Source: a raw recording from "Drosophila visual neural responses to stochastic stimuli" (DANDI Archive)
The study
The authors alter ion channel expression in single cell types of the fly motion-detection circuit and ask how the timing of inputs to the direction-selective T4 and T5 cells relates to the speed tuning of motion detection. Mi1 neurons are excitatory medulla inputs to T4, which respond to moving light edges.

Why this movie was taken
It is one of many recordings made to measure the visual responses of individual cell types, in control and manipulated flies. This is a living female control fly with no manipulation listed (Mi1_GC6f). Mi1 neurons in the optic lobe express GCaMP6f, which brightens as calcium rises; two-photon excitation at 930 nm. One greyscale fluorescence panel. The clip is an excerpt (raw frames 2535-3314 of 11577), 0 to 59.69 s, 195 frames, each an average of 4 raw frames (about 0.31 s per frame, taking the stated 13 Hz as correct; the series header says 3 Hz), so faster changes are blurred. Smoothed by 1 px, fixed contrast, gamma 0.9, enlarged 2x; scale and orientation unknown. Stored frames appear already motion-corrected, so black margins or jumps may occur; bleaching is not corrected. Visual stimuli were used in the session, but their content and timing in this clip are not stored. Horizontal stripes or uniform flicker are probably stray stimulus light. The clip was not chosen for its content and may be uneventful.

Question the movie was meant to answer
Does the calcium signal of Mi1 neurons change over this minute of the visual session, and if so where, when and how uniformly across the labelled tissue?

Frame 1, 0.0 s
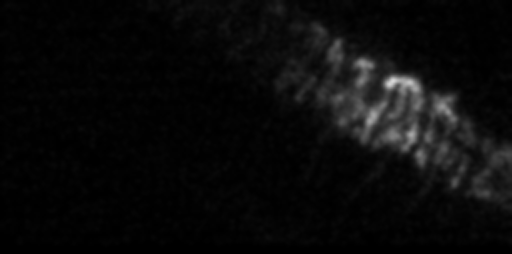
Mi1 neurons repeat about once per column across the medulla of the fly's optic lobe, so neighbouring cells sample neighbouring points in visual space. From other work, each Mi1 sends one process through the medulla, with arbors mainly in layers M1, M5 and M9-10. When light increases, L1 releases less glutamate onto the M1 and M5 arbors and calcium there rises; glutamate-gated chloride channels and GABA-A receptors both shape this sign inversion, so L1 is not the only inhibition involved (PMC6845231). Depolarised Mi1 terminals then excite T4 dendrites with acetylcholine. The timing of this input relative to others contributes to T4's direction and speed tuning, so this control recording supplies the normal Mi1 signal against which altered channel expression can be compared.

Here GCaMP6f outlines the array as an oblique band of roughly parallel columnar processes with tufted arbors at both margins. Very faint neurites continue beyond one margin, so the band may span M1 to M5 with axons heading deeper, though the layers cannot be assigned with certainty. The signal is uneven: one arch-like arbor and the processes beneath it are brightest, while columns toward either end are dimmer. That could mean higher calcium in cells viewing a brighter patch, but expression level and how the focal plane cuts each cell explain it equally well. A single frame gives no baseline, so whether these cells are responding or resting remains open.

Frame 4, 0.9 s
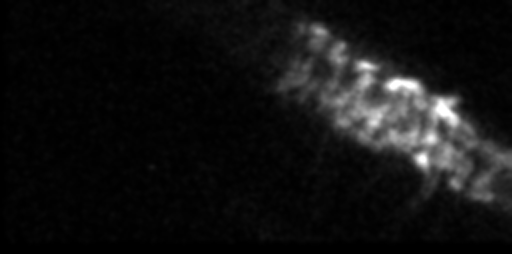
Calcium is probably rising in Mi1 columns along the whole band, as expected if their inhibition has been relieved and they are depolarising. GCaMP6f signal climbs by nearly half by 0.3 s, hardly changes at 0.6 s, then jumps to about twice its starting level at 0.9 s, while the tissue outside the band stays dark, so added stimulus light is an unlikely cause. The rise is shared but uneven in timing and size. The outer-margin arbor next to the arch and a compact swelling at the opposite margin gain most, reaching about 2.5 to 3 times their first level, whereas the already bright arch gains about half. Columns at the near end of the band roughly double too, but do most of this by 0.6 s and add little at 0.9 s.

A rise at both margins fits voltage spreading along each process and opening calcium channels in both sets of arbors. The unevenness could reflect cells viewing different parts of the stimulus. However, the fine processes beneath the arch also blur together at 0.9 s, so a small shift of the tissue or focal plane may contribute. Whether the signal falls back with the structure unchanged will help separate these.

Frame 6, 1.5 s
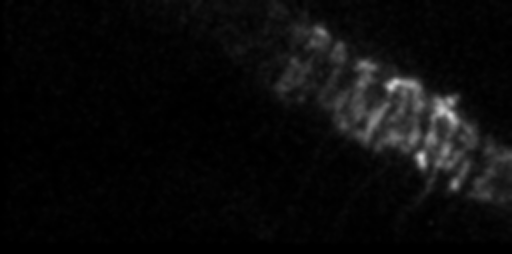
Calcium in the Mi1 columns has probably fallen back, because the GCaMP6f signal drops along most of the band at 1.2 s and again by 1.5 s, in the arbors at both margins and the processes between them. A return within about 0.6 s fits the end of a brief depolarisation: voltage-gated calcium entry slows, pumps and exchangers clear calcium, and GCaMP6f dims within a few hundred milliseconds. A return of L1's glutamatergic inhibition could drive this, but the stimulus timing is unknown.

The structure did not stay unchanged, however. Individual processes and a neurite leaving the inner margin become sharp again as the signal falls, and faint haze appears beyond the far end of the band. Tissue movement or a focal shift therefore contributed to the brightening at 0.9 s. Blur alone should spread light and lower the peaks, whereas the arbors were both blurred and brighter, so a calcium transient remains plausible, though its size and unevenness cannot be trusted.

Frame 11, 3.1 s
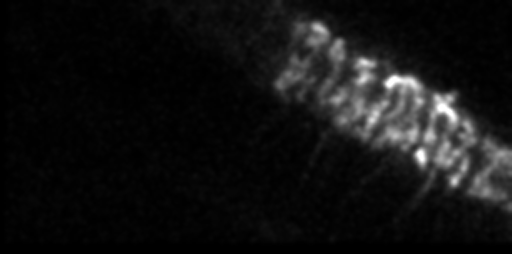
Mi1 calcium is probably swinging up and down across the whole array: GCaMP6f brightens at 2.2 s, falls at 2.5 s to its lowest level in this stretch, then climbs through 2.8 s to a strong peak at 3.1 s, about twice that low. Outer arbors, inner swellings and the processes between them change together, and the axons leaving the inner margin become clearer at the peak. This fits depolarisation spreading through each cell.

Unlike at 0.9 s, the central columns keep their shape and stay sharp as they brighten, so a calcium rise is better supported here. The near-end columns are among the first to climb, gaining most of their rise by 2.8 s, and go above their 0.9 s level. Far-end arbors more than double, while the dim columns beyond them change little, so their gain is not just out-of-focus light gathering into sharper outlines.

Such shared swings could follow widespread luminance changes relayed through L1, but the stimulus timing is unknown. No wave from column to column is resolved at 0.3 s per frame.

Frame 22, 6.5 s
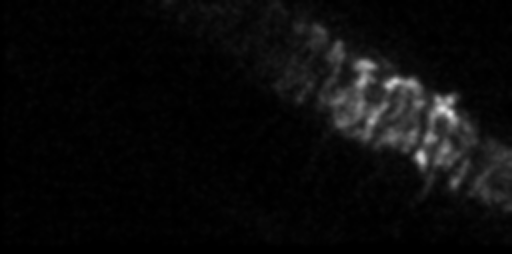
Mi1 calcium probably stays raised across the array for nearly 3 s, then falls abruptly as one. GCaMP6f holds near its 3.1 s level through 5.8 s, with peaks at 4.6 and 5.5 s, interrupted by short shared dips at 3.7 and 4.9 s; by 6.2 s the whole band is dropping and by 6.5 s the mean signal is about half its 5.5 s level. The arch, its neighbouring arbor, the inner swelling and the processes between them share these changes and keep their basic shape, which supports sustained or repeated depolarisation followed by calcium clearance within each cell. Prolonged bright or changing light could drive this. The dips last a single frame, so tissue movement may contribute to them.

The far-end columns recover to about the same level after each dip, so they follow the same raised period as the centre. The final fall is uneven: both ends lose more than half their signal and return nearly to their first-frame level, whereas the arbor beside the arch keeps about two thirds. Cells viewing different parts of a patterned stimulus could diverge this way, but a slight tilt could as well, since the central processes sharpen at 6.5 s.

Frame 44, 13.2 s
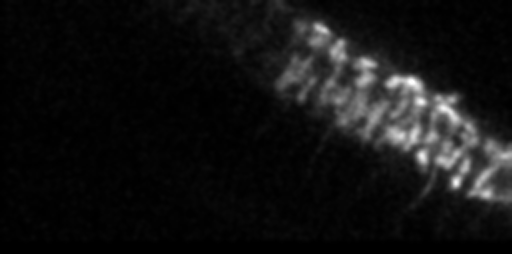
Mi1 calcium probably stays low for about 5 s, then switches back to a raised state across the whole array. GCaMP6f remains subdued in every frame from 6.5 to 11.1 s, with only small bumps, then climbs at 11.4 s and is near its new level by 11.7 s, about 1.7 times the 11.1 s value; it remains high through 13.2 s. So quick and shared a rise, at both arbor margins and in the axons, fits each cell depolarising along its length, perhaps because the visual stimulus changed and relieved inhibition. At 9.8 s the central arbors and the axon leaving the inner margin are already well defined but dim, so sharper focus alone cannot explain their later brightness.

The far-end columns rise with the centre and the near-end columns more than double by 13.2 s, so their dimming at 6.5 s was reversible, not a lasting loss of response or bleaching. Near-end arbors keep brightening from 12.0 to 13.2 s while a central inner swelling dims. Those cells could be responding later, but the blur near 7.7, 8.6 and 10.2 s shows the tissue moves, so focus may contribute.

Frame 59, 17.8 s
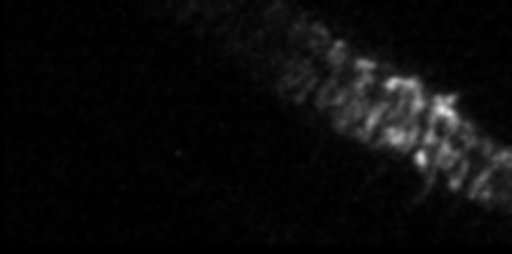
Mi1 calcium probably stays raised until 15.7 s, then drops across the whole array within about 0.3 s. GCaMP6f is high along the band from 13.5 to 15.7 s, apart from one frame at 14.8 s when the processes smear and the axon leaving the inner margin nearly vanishes, so movement or a focal shift explains part of that dip. At 16.0 s arbors at both margins, the processes between them, both ends and the axon all lose roughly 30 to 45 per cent together. This ends a raised period of about 4.5 s, and it comes about 10 s after the similar fall that began at 6.2 s. Such spacing hints that a repeating stimulus, rather than irregular activity, sets these periods, though two falls are too few to be sure. A fall this quick fits voltage-gated entry stopping while pumps clear calcium.

From 16.3 s the columns separate. The compact inner swelling and the arbor beside the arch regain part of their loss and hold it to 17.5 s, the near-end columns recover briefly near 16.9 s, and the far end stays low. By 17.8 s all have weakened. Cells viewing different stimulus regions could do this, but a small tilt combined with stronger central expression could produce the same pattern.

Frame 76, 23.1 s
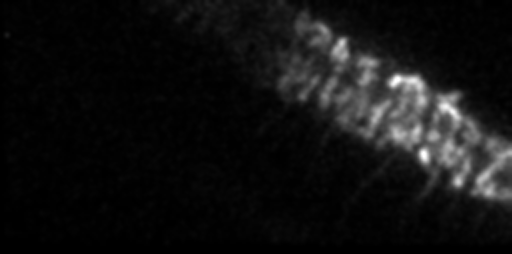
Mi1 calcium probably passes through a low, makes one small rise, then switches back to a raised state across the whole array. GCaMP6f is at its lowest of this stretch from 18.2 to 18.8 s. At 19.1–19.7 s it rises modestly: the arch peaks first, at 19.4 s, and the near-end columns peak at 19.7 s, when they outshine the arch while the far end stays dim. The near-end signal drops again by 20.3 s although processes there remain resolved, which suggests a local calcium transient, perhaps in cells viewing a different part of the stimulus; some small tilt is not excluded.

The main event follows. From 21.2 to 21.5 s the arch, inner arbors, swellings, axons, near-end columns and far-end columns all brighten together with their shapes kept, to nearly twice their 20.9 s level, and they stay up through 23.1 s. The far end joins this first step and does not lag it. This onset comes 10 s after the one at 11.4–11.7 s, so a visual stimulus repeating on about a 10 s cycle is now a likely cause, depolarising Mi1 cells across the array. The dim columns beyond the far end brighten too, as a tissue-wide calcium rise predicts.

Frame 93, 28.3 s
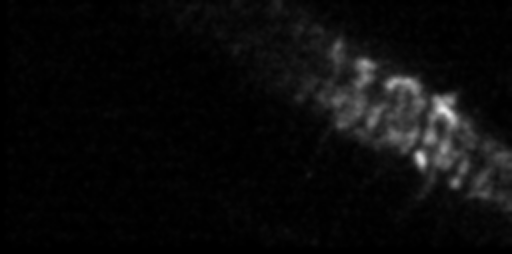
Mi1 calcium probably keeps building across the array to a peak at 25.8 s, then falls abruptly. GCaMP6f is already high at 23.1 s, climbs further from 24.0 s and is strongest at 25.8 s, when arbors at both margins, the processes between them and the near-end columns are all bright. The far-end columns reach their own maximum near 24.3 s and gain little afterwards, so the last part of the climb belongs mainly to the centre and near end. In other flies a single 5 s full-field flash gives an early Mi1 peak that decays to a plateau within 2 s (PMC6845231); this growing signal, with no such early peak, is more like a response to ongoing, changing light.

The fall begins at 26.2 s, about 10 s after the one at 16.0 s and 20 s after the first, so the raised periods now look regular. By 26.5 s two fifths of the signal is gone, yet the arch, individual processes and the axon leaving the inner margin remain resolved, which favours a real calcium fall as entry stops and pumps clear it. The near-end columns lose most.

Signal is lower still by 27.4 s, and processes soften too. Around 28.0–28.3 s the arbor beside the arch and an inner swelling stay somewhat brighter while far-end arbors dim, so cells at different places settle differently or a slight tilt samples them differently.

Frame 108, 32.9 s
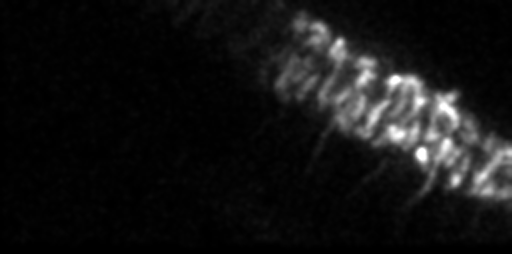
Mi1 calcium probably stays low apart from one short central rise, reaches its lowest point at 30.2 s, then climbs in jumps across the whole array. At 28.9 s GCaMP6f brightens in the arch, its neighbouring arbor and the inner swelling while the far end stays dim; the rise is over by the next frame, and the central structures keep their shape as they dim. So brief a rise could be a short depolarisation or a momentary focal shift.

From 30.5 s the near-end columns, arch and inner arbors recover together, with the near-end columns gaining most in proportion by 30.8 s and the far end and inner swelling following by 31.1 s. Signal drops everywhere in a single frame at 31.7 s, rebounds at 32.0 s and then climbs to a strong peak at 32.9 s, when arbors at both margins are bright and several axons leaving the inner margin stand out. Depolarisation along each cell would produce this shared rise, although sharper focus probably adds to it. The step up at 32.0 s comes about 10 s after the one at 21.5 s, so a fourth raised period is starting on time, this time less cleanly. The inner arbors beneath the arch exceed their 28.9 s level, whereas the arbor beside it roughly matches.

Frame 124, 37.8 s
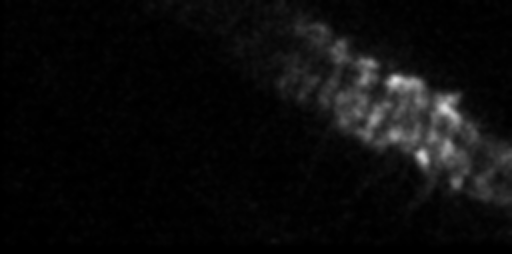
Mi1 calcium probably stays raised across the array until 36.0 s, then falls unevenly, with the centre briefly rebounding before everything dims. GCaMP6f dips at 33.5 s, then exceeds its 32.9 s level at 34.8 s and again at 36.0 s, when arbors at both margins, both ends and the axons are all bright; a brief shared dip at 35.4 s comes between. Most arbors keep their shape throughout, fitting sustained or recurring depolarisation along each cell. This fourth raised period, from about 32 to 36 s, keeps the roughly 10 s spacing of the earlier ones.

After 36.0 s the near-end columns drop steadily, while the arch, the arbor beside it and the compact inner swelling brighten again at 36.9 s. Widespread luminance alone would not drive neighbouring columns in opposite directions; cells viewing different stimulus regions could. Yet the inner arbors beneath the arch do not join the rebound and stay well below their 32.9 s level, although the arch itself is about as bright. Calcium could differ between arbors of one cell, but these may be different cells, and a tilt sampling different parts of each column is at least as likely, since central processes also sharpen.

By 37.8 s all columns have dimmed, the ends most, as expected if depolarisation has ended and calcium is being cleared. Some softening of the processes suggests a small focal shift as well.

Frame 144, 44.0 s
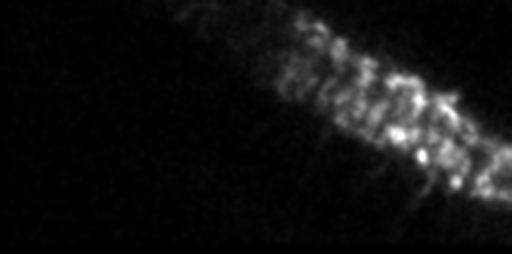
Mi1 calcium probably stays low apart from a modest central rise, then returns to a raised state across the array from 41.8 s. GCaMP6f brightens at 38.5–38.8 s in the arch, the arbor beside it and the compact inner swelling, and these dim by 39.7 s while fine processes and axons stay resolved, which fits calcium clearance after a weak depolarisation. Arbors at both margins and the near-end columns jump together at 40.9 s, but by 41.5 s every part of the band has lost nearly half its signal again. That drop is so brief that a focal shift could contribute.

All regions rebound at 41.8 s, and by 43.1–44.0 s the band is about twice its 41.5 s level, with arbors at both margins, the near-end and far-end columns and the axon all bright. This fifth raised period again follows the previous one by about 10 s, so the same repeating drive probably caused it.

Within it, the arch's near-end shoulder and the inner arbors beneath it keep gaining until they outshine the arch's far-end shoulder, which had been brighter at 40.9 s. The change is progressive over about 3 s while the axon stays bright. Separate cells contributing to the arch may respond differently, or a slow tilt may sample other branches.

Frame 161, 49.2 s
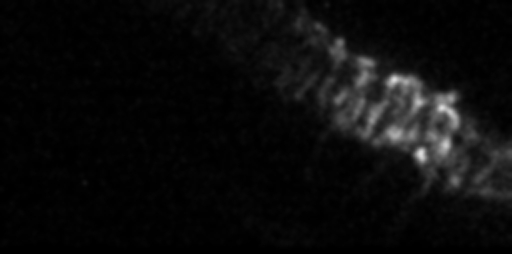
Mi1 calcium probably dips for one frame, peaks across the array at 45.5 s, falls abruptly at 46.2 s and then declines slowly, persisting longest in the central columns. GCaMP6f dims everywhere at 44.3 s and recovers by 44.6 s; arbors at both margins, the processes between them, both ends and several axons then brighten together, fitting depolarisation along each cell. Good focus may add to this peak.

By 46.2 s the band has lost about a third of its peak signal, the two ends nearly half or less remaining in the near-end columns. The drop comes about 10 s after the previous raised period ended, so the fifth one closes on the same schedule. At 47.4 s near-end processes and axons are dimmer yet still sharp, which favours calcium clearance as depolarisation wanes. Near-end columns hold about this level until 48.0 s and then weaken further, while the compact inner swelling and inner arbors rise again briefly at 48.9 s before falling by 49.2 s. Far-end processes at 49.2 s are finely resolved and still dim, so blur cannot explain everything. Differing stimulus regions remain possible.

The arch's near-end shoulder matches its far-end shoulder through 45.8 s and weakens relative to it only as the whole band falls, so that extra gain belonged to the raised period.

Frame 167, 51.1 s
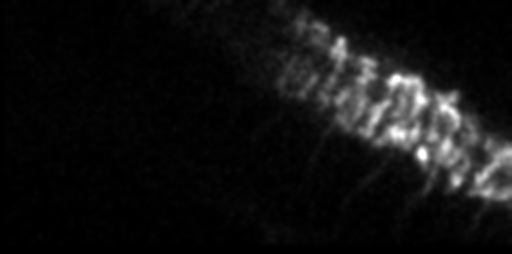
Mi1 calcium probably shifts between columns, falls to a shared low, then climbs steeply across the array. At 49.5 s GCaMP6f brightens in the arch's far-end shoulder, the far-end columns and the near-end columns, while the arbor beside the arch and the compact inner swelling dim. Differing stimulus regions could do this, but so could a small tilt. Signal stays low along most of the band at 50.2–50.5 s.

The rise that follows is among the better-supported ones. At 50.5 s several axons and the central processes are already sharp yet the arbors are dim, so refocusing alone cannot explain the climb through 50.8 to 51.1 s. Arbors at both margins and the processes between them brighten with their shapes kept, as expected if each cell depolarises along its length. The near-end columns more than double, whereas the arch and the far end each gain by half to two thirds, so both ends take part. Any order between columns is only suggestive at this sampling. This onset comes about 10 s after those near 41 s, and so probably begins a sixth raised period driven by the same repeating stimulus.

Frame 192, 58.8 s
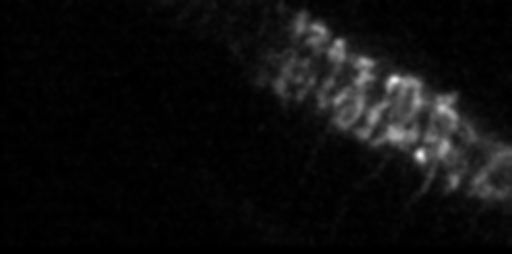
Mi1 calcium probably stays raised across the array until 56.3 s, then drops abruptly and drifts lower. GCaMP6f jumps at 52.3 s, reaches its highest level of the recording at 53.8 s and is high again from 54.8 to 56.3 s. The arch, the inner arbors beneath it, the far-end columns and the axons brighten with shapes kept, as expected if depolarisation keeps calcium high along each cell. Near-end columns gain little by 52.3 s but are well above their 51.1 s level by 53.8 s.

Short dips interrupt this at 52.0 and 54.5 s. In both, the bright band dims while very dim columns beyond the far end brighten or come into focus, so the tissue probably tilted; these dips are poor evidence of a calcium change. The longer raised period differs, because bright and dim columns rise together.

At 56.6 s the whole band falls by about a third in one frame, about 10 s after the drop at 46.2 s, which fits depolarisation ending on schedule and calcium being cleared. Signal recovers slightly at 57.5 s, when processes blur, and is lower by 58.2–58.8 s, when they are sharp again. Near-end columns lose most while far-end arbors regain definition, so a tilt may exaggerate this contrast. So strong a signal this late makes bleaching an unlikely cause of the fall.

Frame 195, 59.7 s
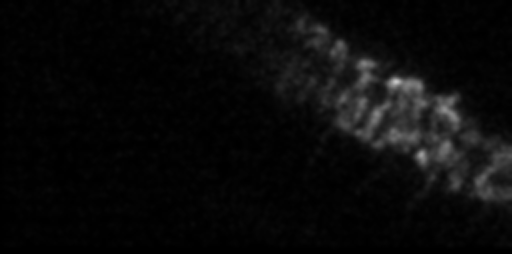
Mi1 calcium probably holds or rises briefly in the centre, then falls across the array as the clip ends. At 59.1 s GCaMP6f brightens along the arch's near-end shoulder and in the arbor beside it, the compact inner swelling stays bright and the axons remain visible, while the far-end columns dim. By 59.4 s every part of the band has dropped, the near-end columns included, and by 59.7 s it remains about as low, with at most a slight near-end recovery. The arch, its far-end neighbour and one process between them stay resolved, which favours calcium clearance, although fading axons suggest some focal shift too. Signal has now returned to about its level in the first frame.

Over the minute, Mi1 calcium most likely switched between raised and low states on a regular cycle of about 10 s, six times in all, across every labelled column and at both arbor margins. Spontaneous activity would rarely be so regular, so a repeating visual stimulus is the probable driver. No stimulus record confirms this, and tissue movement makes the single-frame dips and finer column-to-column differences uncertain.

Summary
Mi1 neurons repeat across medulla columns and relay light increases to T4. From other work, light lowers glutamate release from L1, and glutamate-gated and GABA-gated chloride channels together shape the resulting Mi1 calcium rise (PMC6845231). Here GCaMP6f suggests that Mi1 calcium alternated between raised and low states on a regular cycle of about 10 s. Six raised periods ran roughly from 3 to 6, 11.4 to 16, 21.5 to 26, 32 to 36.5, 42 to 46 and 51 to 56.5 s, the first after a short rise at 0.9 s and several with ragged starts. Signal in them averaged 1.4 to 1.9 times that of the following low. It usually built up through the period and then dropped by about a third within 0.3 to 0.6 s. Peaks did not decline, so bleaching is not evident, and closing levels resembled the opening frame because both fall in the low part of the cycle. Mi1 input and voltage were not measured.

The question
Largely answered. The signal changes, repeatedly and across all labelled columns, at both arbor margins and in the axons. The ends of the band nearly double, whereas the centre rises by about a third to a half. The same processes remain recognisable in raised and low periods, and dim and bright columns rise together, so a real calcium change is the best explanation; small shifts partly in step with the cycle may add to it. Single-frame dips, such as those at 14.8, 52.0 and 54.5 s, are different: processes smear, or dim columns come into focus as the band fades, so movement probably explains much of them. The steady 10 s timing makes a repeating visual stimulus the likely driver. Another control fly showed a similar rhythm for part of its clip and a third did not, as expected if stimuli differ through a session. Without stimulus records this remains an inference.

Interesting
1. The raised signal tends to grow for several seconds before an abrupt fall. A single 5 s full-field flash instead gives an early Mi1 peak that decays to a plateau within 2 s (PMC6845231). Ongoing changing light, calcium or probe build-up, or behavioural state could explain the difference. Confidence is moderate for the shape, low for its cause. Aligning the trace to the stored stimulus and comparing flashes with moving or flickering patterns would test it.

2. Both ends of the band vary about twofold, the centre much less, and near-end columns make extra rises, as at 19.7 s. They may view different stimulus regions, or central cells may carry more resting fluorescence. Confidence is moderate that the difference is real, low for its cause. Receptive-field mapping with a calcium-insensitive red reference would separate these.

3. In successive raised periods the inner arbors beneath the arch gain on the arch itself, from equal brightness to about 1.3 times. Local inputs or channels could separate calcium between layers, but a slow tilt or different cells in the two arbors could do the same. Confidence is low. Sparse labelling with fast volumetric imaging would test it.

